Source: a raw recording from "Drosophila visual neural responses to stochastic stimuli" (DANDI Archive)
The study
The authors changed ion channel expression in single cell types of the fly motion-detection circuit, and asked how the timing of excitatory and inhibitory inputs sets the speed tuning of the direction-selective T4 (light edges) and T5 (dark edges) cells.

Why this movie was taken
It is one of many recordings made to compare manipulated flies with controls. By its label, this living female is a genetic control: it carries the RNAi transgene against the calcium channel cacophony (cac) with no target cell type. T4 and T5 neurons in the optic lobe express GCaMP6f, brighter when calcium rises; two-photon imaging, 930 nm. Left: fluorescence, fixed contrast. Right: dF/F against each pixel's 25th percentile in this clip, -38.3% (black) to +422.4% (white). The clip covers 0 to 59.69 s, 195 frames, each averaging 4 raw frames (about 0.31 s, assuming 13 Hz; the series header says 3 Hz), so faster changes are blurred. It is only the first 780 of 12762 raw frames. Random gratings were among the session's stimuli; what was shown here, and when, is not stored. Stripes or uniform flicker are probably stray stimulus light; black margins and jumps can come from motion correction. Scale and orientation unknown.

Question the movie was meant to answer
How does calcium in T4 and T5 neurons behave over time during a visual-stimulus session in a control fly?

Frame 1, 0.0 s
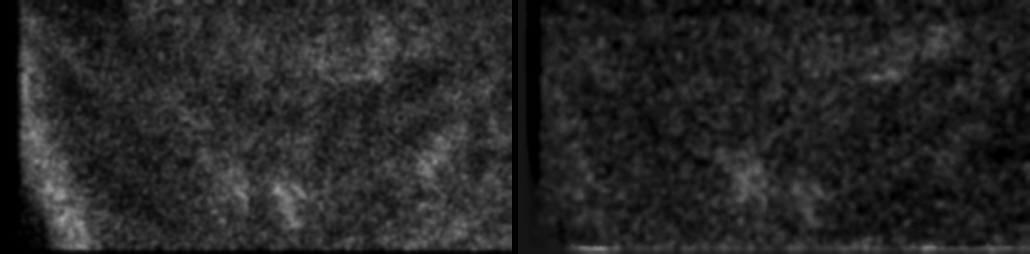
T4 and T5 neurons compute the direction of visual motion in the fly's optic lobe. From other work, T4 dendrites in the medulla collect signals about brightening and T5 dendrites in the lobula collect signals about darkening. Each cell receives excitatory and inhibitory inputs from neighbouring points in visual space with different delays, so motion in its preferred direction depolarises it most. Calcium then enters through voltage-gated channels, and the axon terminals, sorted by preferred direction into four lobula plate layers, release transmitter. Cacophony is the pore-forming subunit of the main presynaptic calcium channel, so knocking it down in an input cell should alter that input's strength and timing. Here the RNAi has no target cell type, so the circuit should be near normal and serves as the baseline for the manipulated flies.

At the start, most of the T4/T5 neuropil sits near its resting calcium level, with dF/F low and grainy. A few small patches of neurites are modestly raised, probably local groups of processes with overlapping receptive fields, though noise could contribute. The curved band along one edge is bright in fluorescence but hardly raised in dF/F, so it probably reflects dense or strongly labelled processes rather than activity. Which neuropil layer this is cannot be told yet.

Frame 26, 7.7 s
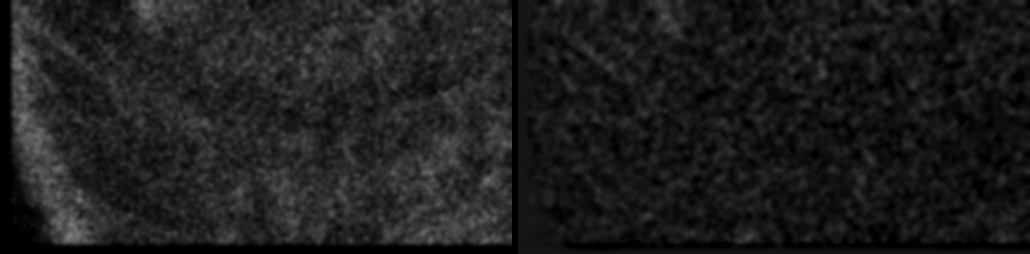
The T4/T5 neurons spend most of this interval near their low calcium level. The patches raised at the start are gone by 1.2 s and do not return, leaving dF/F low and grainy across the neuropil. If they were calcium signals, the drop fits a brief input ending, with calcium pumped out and GCaMP6f releasing it, which takes a few hundred milliseconds in other work. The tissue also shifted over that first second, so some neurites may simply have left the focal plane.

Such quiet is expected of cells that, in other work, fire little transmitter-releasing calcium without preferred motion. Either no effective motion was shown, or it drove these cells too weakly to detect.

From 6.5 s a small group of processes at the neuropil's cropped margin brightens, and it persists at 7.7 s with only a faint dF/F rise. This may be a weak local response, but a slight depth shift could also do it: a thin oblique neurite becomes clearer nearby.

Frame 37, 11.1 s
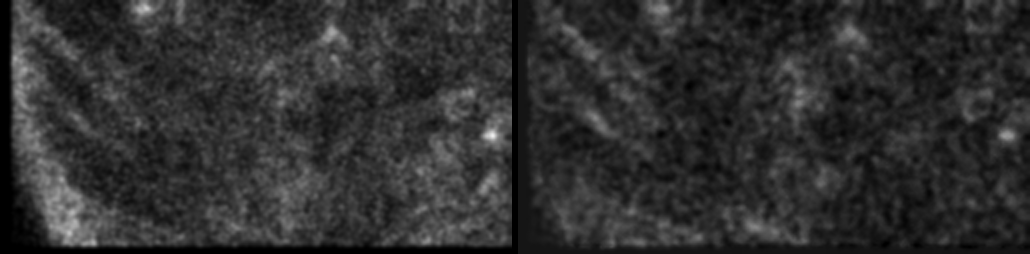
The T4/T5 neurons leave their quiet state, and small groups of processes raise calcium one after another. The neuropil is still low at 8.3 s. From 8.9 to 9.2 s, fine branched processes brighten far from the curved band. An oblique group nearby then rises, peaking around 10.2–10.5 s and much weaker by 11.1 s. Strands beside the band appear at 10.2 s and a separate cluster at 10.5 s. A compact, possibly bouton-like spot is raised from 9.5 s, dips around 10.8 s and recovers at 11.1 s. Part of the band's fluorescence also rises by nearly half, so it is not purely inactive.

Because T4/T5 cells are retinotopic in other work, this staggered recruitment probably reflects contrast edges reaching different receptive fields, with each group depolarising and calcium entering through voltage-gated channels. The order is too patchy to infer a motion direction. From 8.6 s the quiet interior also gains fluorescence by a similar amount in dim and brighter tissue, as stray light from a brightening screen would. If so, T4 cells, which respond to light edges, are the likelier responders. Depth shifts could reveal some strands, but such varied onsets and decays favour real activity.

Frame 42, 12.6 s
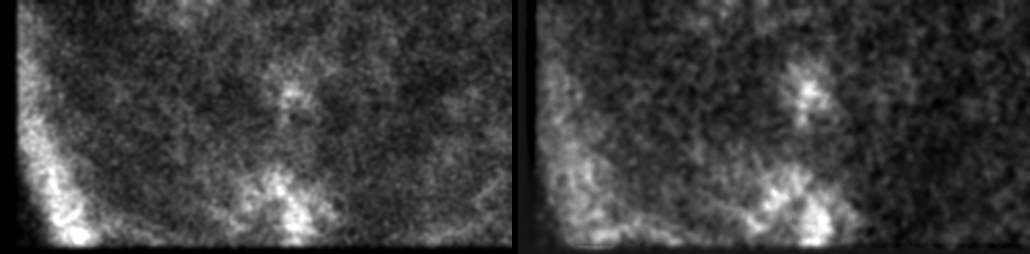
A wave of calcium sweeps across the T4/T5 array as neighbouring neurons are recruited in sequence, each group staying raised for only about 0.3–0.6 s. At 11.4 s oblique neurites near the curved band light up with a cluster at their ends. By 11.7–12.0 s the cluster contains very bright, bouton-like spots, then activity passes to new neurites farther along, reaching the cropped margin by 12.6 s. The band's fluorescence rises two- to threefold, and its peak runs along it in the same sense between 12.0 and 12.6 s, so the band is now clearly active.

Band, neurites and cluster probably belong to the same cells. In other work T4 dendrites lie in the innermost medulla layer, T5 dendrites in the first lobula layer, and the axons of both end in four lobula plate layers (PMC6361130). The band is therefore probably one of these dendritic layers, the neurites axons and the cluster terminals. In a retinotopic map, such travel fits an edge crossing successive receptive fields, each cell depolarising and then being cleared of calcium. A second, weaker patch advances roughly the opposite way, perhaps in another layer or driven by another stimulus element. This ordered handover makes depth shifts an unlikely main cause.

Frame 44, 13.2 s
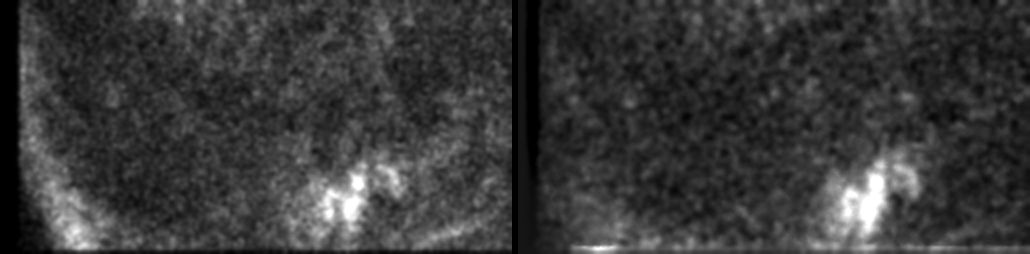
The wave of T4/T5 activity narrows to one site near the cropped margin, where calcium surges and then passes to neighbours farther from the band. By 12.9 s, diffuse neurites have given way to compact, lobed structures that exceed the dF/F display range, with a curved process rising beside them. By 13.2 s the brightest activity has moved on and another hooked process is active beyond it, while the first lobes have weakened.

The lobes are probably varicosities or terminals, where a small volume and dense voltage-gated calcium channels would give large, brief rises. The handover continues the earlier direction, as expected if an edge is still crossing successive receptive fields.

The separate central patch has mostly faded by 12.9 s, and the band by 13.2 s, suggesting their drive has ended and calcium is being cleared. Tissue shift may exaggerate these drops, because registration artefacts appear at the margin, but the local surge is too large and orderly to be mainly movement.

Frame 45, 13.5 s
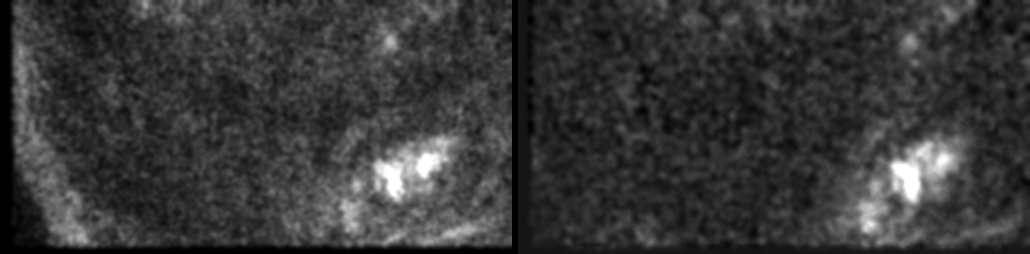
The wave of T4/T5 activity advances one more step away from the band. The hooked process, only moderately raised at 13.2 s, now carries the strongest calcium signal and exceeds the dF/F display range. A compact spot beyond it has risen strongly from near baseline, while the lobes that led at 13.2 s have shrunk to a weaker patch by the margin, still well above rest. Trailing, peak and leading sites thus coexist, as expected if an edge leaves some receptive fields while entering the next. Each site probably depolarises briefly, then loses calcium as drive ends, and perhaps as delayed inhibition arrives, though inhibition cannot be seen here.

The hook brightens almost in place and the band barely moves, so sideways tissue shift does not explain the handover; a depth change could still sharpen the lobes' loss.

A small, isolated spot well away from the wave also rises modestly, possibly a terminal of another cell with a separate receptive field. The band stays near baseline.

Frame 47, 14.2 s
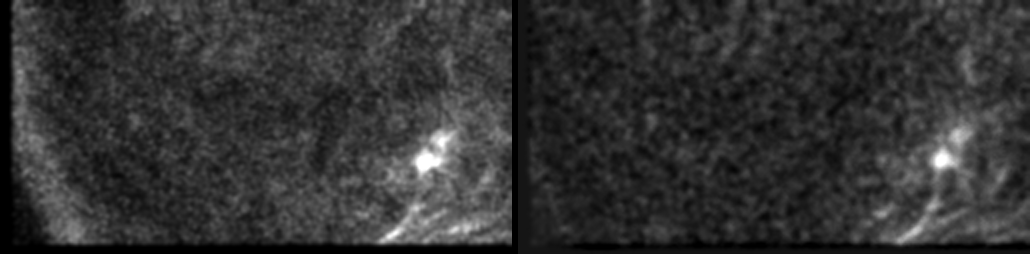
The T4/T5 wave takes one more step and then holds at its new site. By 13.8 s the hook that led at 13.5 s is falling, though still well above rest, while the compact spot beyond it exceeds the dF/F display range and a smaller neighbour farther on brightens. By 14.2 s the hook is weak, but the compact spot has lost little of its calcium and no comparably strong site has yet appeared beyond it. The edge may still be within this group's receptive fields, or GCaMP6f, which takes a few hundred milliseconds to decay, may be holding the signal up.

A thin neurite from the cropped margin emerges at 13.8 s and by 14.2 s appears to reach the bright spot, with fainter neurites alongside. This supports the spot being a varicosity or terminal on an axon-like process. The neurite sharpens after the spot has peaked, too late for electrical spread within one cell, so it may belong to another cell recruited later, or a depth shift may have revealed it.

The isolated spot fades by 13.8 s, consistent with a brief response, though movement could contribute.

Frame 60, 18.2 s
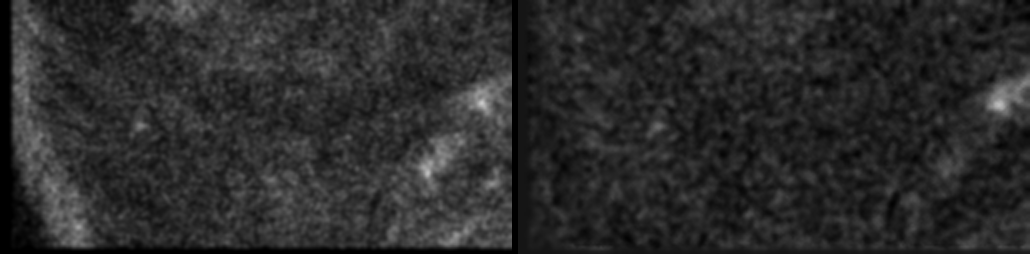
The T4/T5 wave takes its last visible step, then gives way to weaker, longer activity. At 14.5 s the earlier spots weaken while several small sites light up beyond them, and at 14.8 s one compact site there peaks above the dF/F display range. The thin neurite has gone by then.

The trailing spot rises again by 15.1 s, and the two sites stay moderately raised, with uneven strength and a faint strand between them at 16.0 s, until the trailing one fades by 18.2 s; the outer one is still raised then. One passing edge would not explain this. Repeated edges or lingering weak drive are likelier, though depth shifts could contribute. At 18.2 s the trailing site is still visible in fluorescence but barely raised in dF/F, suggesting dense labelling or frequently raised calcium.

Activity by the cropped margin fades by about 17 s. At 16.9 s a small bouton-like spot near the band brightens with a thin neurite and then weakens, probably a separate cell responding.

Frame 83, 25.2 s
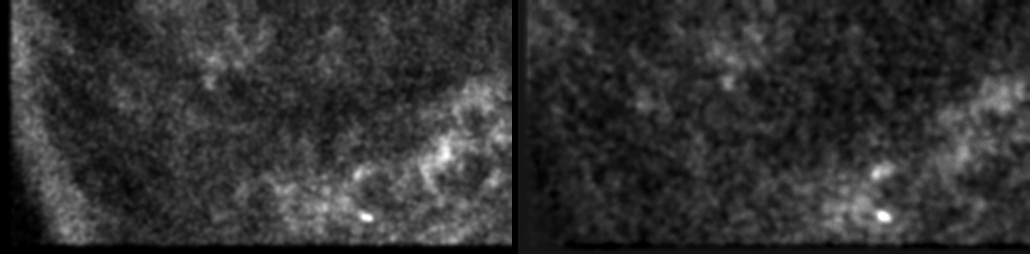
The T4/T5 neurons settle back to rest, then a second bout begins in the far neuropil and a new wave sets out from beside the band. The last sites of the earlier wave lose most of their calcium by about 20 s, and the neuropil is near baseline by 21.5 s, so its drive has probably ended.

By 21.8 s an oblique strip of neuropil far from the band has risen, followed at 22.2 s by a compact, bouton-like spot at the cropped margin. Both stay raised to 25.2 s, far longer than each site in a wave, suggesting repeated edges or sustained drive.

At 23.4–24.0 s a compact cluster near the band surges, and calcium then passes step by step to groups farther away at 24.3, 24.6 and 24.9 s, reaching the bouton-like spot by 25.2 s. The spot, weakest at 24.6 s, recovers as the front arrives, as expected if fresh input recruits its neighbourhood. This retraces the first wave's curved path in the same direction, so the same retinotopic strip of terminals is probably being crossed again by an edge moving the same way. Unlike in the first wave, the band stays almost quiet. The responding cells may therefore be of the other type, T5 instead of T4 or the reverse, with dendrites outside this field.

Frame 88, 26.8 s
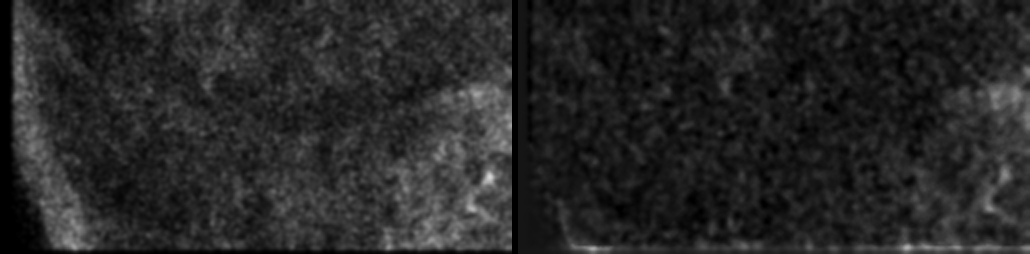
The second wave of T4/T5 calcium enters the far strip and runs along it, completing a crossing of the array away from the band. At 25.5 s the strip strengthens along much of its length while the bouton-like spot by the cropped margin is at its brightest. By 25.8 s that spot is fading, and calcium concentrates in a compact, ring-like group of processes farther along. The group weakens by 26.2 s and is nearly at rest by 26.5 s, when activity persists at the strip's far end and in small spots beyond it. At 26.8 s only a weak patch and a thin branched process there remain raised.

This fits an edge leaving one set of receptive fields and entering the next. The strip's earlier long rise began before the front arrived, so it was probably a separate response on which the wave is now superimposed. From 25.8 s the quiet interior also loses fluorescence evenly, as stray light from a darkening screen would. With the band still quiet, this points to dark edges and T5 cells, although neither is certain. The ring may be an arbor wrapping unlabelled processes. Registration edges at 26.5–26.8 s show tissue movement, which may hasten the last losses, but the ordered handover began before it.

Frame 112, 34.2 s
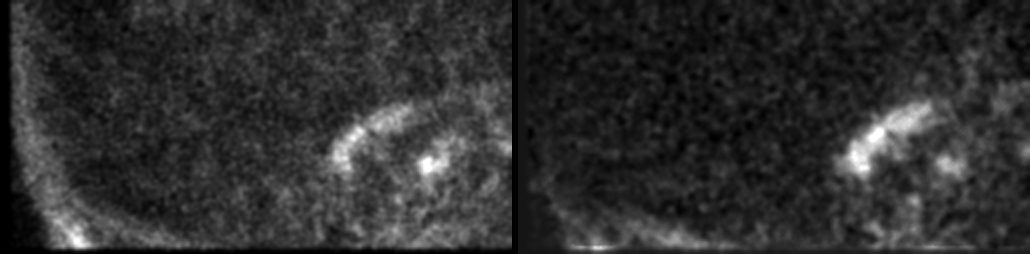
The T4/T5 neurons return to rest for several seconds, then a third wave sets out from the far neuropil toward the band. The last activity of the second wave is gone by 28.0 s. Apart from the band's end at the cropped margin, which brightens by about half around 28.6–30.5 s and fades, dF/F stays near baseline through 32.6 s, so these cells probably received little effective motion.

At 32.9 s a small ring-like patch of far neurites is raised. By 33.2 s compact spots at the far field edge are strongly active, by 33.5 s processes just inside them, and by 33.8 s a patch nearer the band together with a bouton-like spot. By 34.2 s the peak lies at the band-facing end of an arc of processes, and the first spots have largely faded. This stepwise handover, every 0.3 s or so, fits an edge entering successive receptive fields, now from the other side of the array than in the two earlier waves.

The band's end and a strand curving off it along the cropped margin also begin to rise. Tissue movement may help bring the strand into view, but it is unlikely to explain the much stronger arc.

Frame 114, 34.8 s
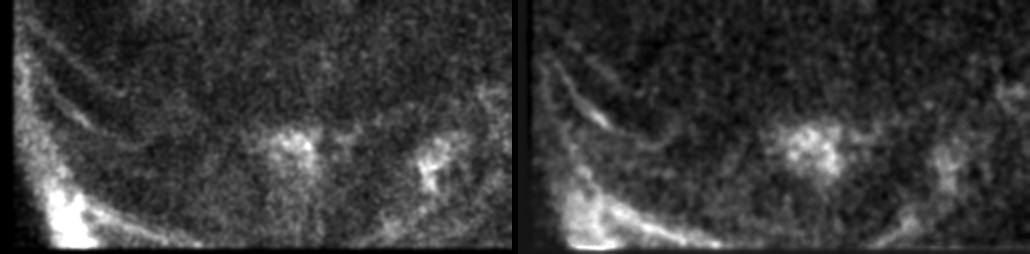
The third wave of T4/T5 calcium keeps advancing toward the band, opposite to the two main waves before. The arc's far end has largely lost its calcium by 34.5 s, while lobed processes around small gaps light up at its near end. By 34.8 s these have given way to a broader, more diffuse patch closer to the band. The wave runs along a curved strip parallel to, but clearly apart from, the one the first two waves followed. In other work terminals preferring front-to-back and back-to-front motion occupy neighbouring lobula plate layers (PMC5582866), so the two strips are probably layers with opposite preferred directions, each recruited by its own direction of motion.

The bouton-like spot inside the arc, which lies on the earlier strip, dims at 34.5 s and its neighbourhood partly recovers by 34.8 s.

The band's end by the cropped margin now rises to two or three times its resting fluorescence, its strand brightens with it, and thin, curved neurites appear beside them by 34.8 s. Neurites in the same places lit up when the band joined the first wave, so they are probably axons being recruited with it; a depth shift may add to their sharpness.

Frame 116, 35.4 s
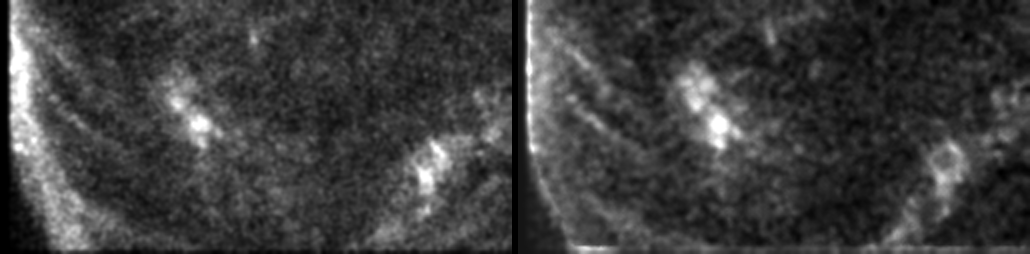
The third wave of T4/T5 calcium keeps travelling toward the band, in two roughly equal steps. By 35.1 s the patch that led at 34.8 s has dropped to a weak trail while a diffuse group nearer the band is active. By 35.4 s this has faded too, and calcium surges in a chain of compact lobes closer still, one exceeding the dF/F display range. Such even steps fit an edge crossing successive receptive fields at a fairly steady speed; the lobes are probably terminals or varicosities.

The band carries its own wave. Its peak runs from the end at the cropped margin at 34.8 s to the opposite end by 35.4 s, doubling or tripling the resting fluorescence as it passes, while the strand and curved neurites weaken. This reverses the band's sequence in the first wave, as a dendritic layer should when the same cells' receptive fields are crossed the other way. The tissue shifts a little at the same time, but far too little to produce a sweep along the whole visible band.

Far from the wave, on the strip used by the first two waves, the bouton-like spot stays bright and a ring of processes rises in dF/F. This persistence suggests repeated or sustained drive there, with some contribution from depth shift possible.

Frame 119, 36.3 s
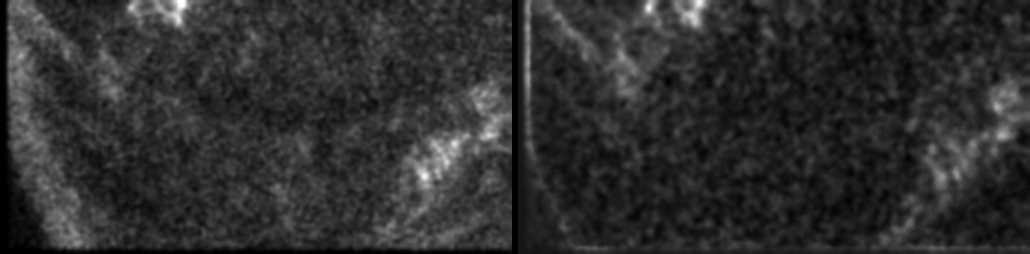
The third wave of T4/T5 calcium runs down as it nears the band, while a new strong site appears elsewhere. By 35.7 s the bright lobes have given way to a weaker, diffuse patch slightly nearer the band. Only small puncta remain beyond it at 36.0 s, then a faint patch at the tip of an oblique neurite at 36.3 s. The edge has probably left most of these receptive fields, so entry stops and calcium is cleared.

From 35.7 s, compact lobes at the field's cropped edge surge and stay active, becoming a lobed group by 36.3 s; being cut off by that edge, they may be terminals of the next cells recruited. The neurite brightens with them, then weakens, so it may be an axon responding only briefly.

The band falls almost to baseline, as its wave has passed. The arc that led the wave at 34.2 s has been quiet since about 35 s. The far sites still raised are a separate group, on the strip that carried the first two waves. This group stays moderately active and its outer end rises again, which suggests repeated or sustained drive there and argues against movement as the sole cause.

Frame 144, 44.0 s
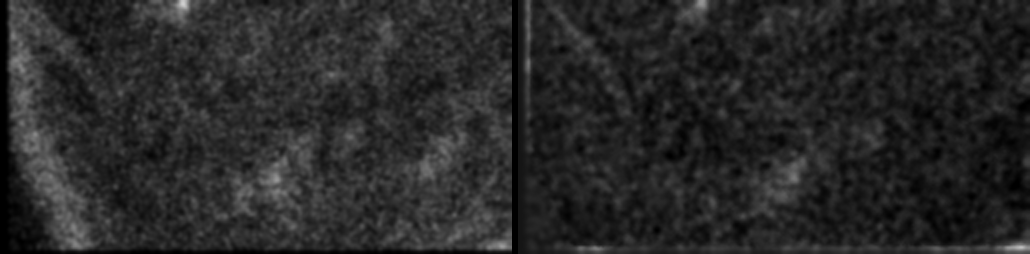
The far T4/T5 group on the first waves' strip holds its calcium long after the third wave, then loses it over several seconds, leaving weak activity in the neuropil between it and the band. The group strengthens again at 36.9–37.2 s, concentrated in compact lobes and short curved processes around a small gap. These shrink through 38.8 and 40.0 s and are near baseline by about 41 s. Photoreceptor measurements put the GCaMP6f off-rate at about 200 ms (PMC5472182), so a fall taking about two seconds to halve suggests drive that weakened gradually, though a slow depth drift could contribute. The group's inner part still shows in fluorescence at 44.0 s with little dF/F, so it is probably densely labelled.

The lobes at the field's cropped edge drop by 37.5 s but stay modestly raised throughout. At 40.0 s a thin neurite and small patches appear between the far group and the band, then fade; by 44.0 s an oblique patch slightly nearer the band has risen. This may be weak local recruitment, too slow and faint to call another wave. The thin strand off the band at 44.0 s may be movement bringing it into view.

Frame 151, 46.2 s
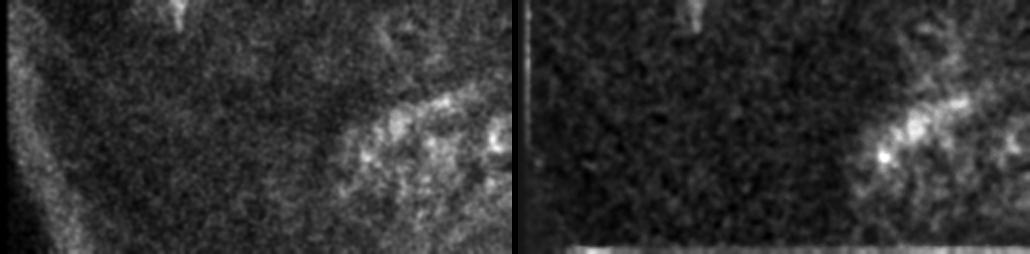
A fourth bout of calcium sweeps through the far T4/T5 neuropil toward the band, repeating the third wave's direction and following the same strip. The oblique patch loses its calcium by about 44.9 s, so its weak drive has probably ended. Small spots at the far field edge rise at 45.2 s and neighbouring processes at 45.5 s; by 45.8 s an oblique group is strongly active, and by 46.2 s the peak lies in a chain of compact lobes nearer the band, brightest at its leading end. The lobes are probably varicosities or terminals of cells newly reached by an edge, with calcium entering through voltage-gated channels.

Unlike the narrow steps of the third wave, processes behind the front stay moderately raised, so many cells may be driven together or GCaMP6f may not have decayed yet. A registration edge widens at 46.2 s, so movement may add to the apparent spread, but probably does not account for so large a dF/F rise.

The lobes at the field's cropped edge surge again from 44.9 s, peak strongly at 45.2 s and are falling by 45.8 s, before the main front forms, so they probably have their own drive.

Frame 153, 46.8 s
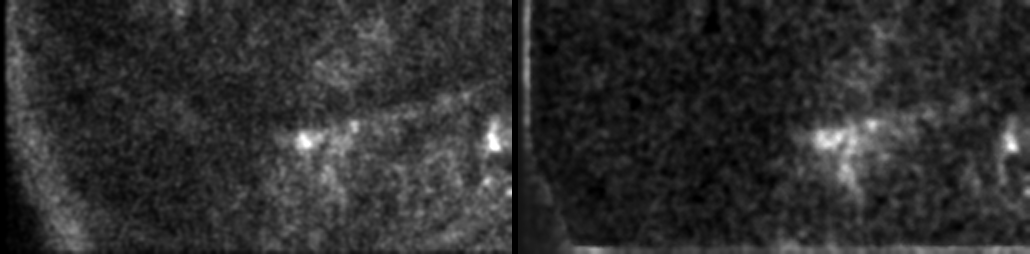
The fourth T4/T5 wave keeps moving toward the band and narrows as the cells behind its front lose calcium. By 46.5 s the strong lobe chain has become a broader, slightly weaker group of small puncta and curved processes, with only a faint rise just ahead. By 46.8 s that leading site holds a compact, bouton-like calcium peak with a short branch beside it, while the trailing chain has thinned and weakened, most of all at its far end. Many trailing sites thus clear within about 0.6 s, so the overlap in the last note was probably lingering calcium and indicator decay, not sustained drive. An edge entering new receptive fields as it leaves others would explain this. The band stays quiet, as in the second wave but not the first or third, so this crossing probably drives the cell type whose dendrites lie outside the field.

A bouton-like spot far behind the front strengthens in place from 45.8 s and peaks at 46.5 s. This looks like separate or repeated drive, and its fixed position argues against sideways shift, though depth changes could sharpen the handover. The process at the field's cropped edge fades to baseline, so its longer response has probably ended.

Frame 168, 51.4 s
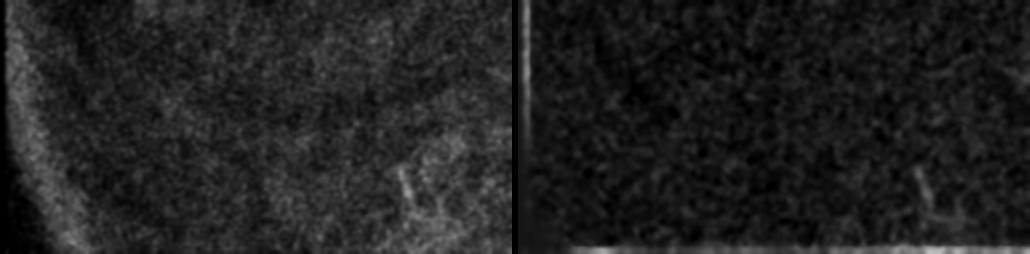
The fourth T4/T5 wave takes three more steps toward the band, then the array returns to rest. The peak passes to a lobed cluster at 47.1 s, a nearer one at 47.4 s and a nearer one still at 47.7 s, with a weak strand trailing behind and a separate curved neurite raised toward the cropped margin. At 47.7 s further processes at the opposite field edge also light up. The lobes are probably terminals or varicosities of the next cells the edge reached. The band itself does not join.

By 48.0–48.3 s the cluster has lost most of its calcium. Only a weak patch, a small spot slightly nearer the band and a few scattered patches remain, and these fade by about 50 s. The fast drop fits drive ending and calcium being cleared. The quiet interior loses fluorescence evenly until about 51 s, as it would with stray light from a dimming screen. Dark edges driving T5 cells would fit both this dimming and the quiet band. The bouton-like spot behind the wave is still bright at 47.4 s, weaker at 48.3 s and gone by about 49.2 s, so its separate drive has probably also ended.

From 49.5 s a far patch rises slightly, leaving a short, branched neurite with faint dF/F at 51.4 s. This may be a weak local response or a process brought into focus.

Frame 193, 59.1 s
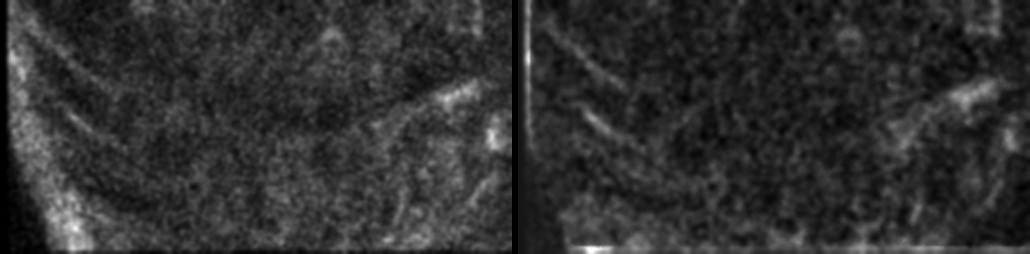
The T4/T5 neurons rest for about five seconds, then a fifth bout begins by replaying the opening of the first. The branched neurite has lost its signal by 52.6 s, and dF/F stays near baseline through 56.9 s apart from faint, brief spots, so these cells probably received little effective motion.

At 57.5 s a compact, bouton-like site at the far field edge rises, peaking at 58.2 s with fine processes by the cropped margin. As that site weakens, an oblique strip with a lobed, brighter end rises from 58.5 s, then slender curved neurites beside the band, and by 59.1 s the band itself brightens. The same places lit up in much the same order about 48.7 s earlier, at 8.9–10.5 s. So close a repeat points to the same stimulus being shown again; chance depth shifts would not recur in sequence. The quiet interior also brightens evenly from 57.5 s, as in the first and third bouts, which again suggests a brightening screen and mainly T4 cells.

No single travel direction can be read yet. The band, the slender neurites and the waves' terminals respond together only in such brightening bouts, which supports the band being a T4 dendritic layer.

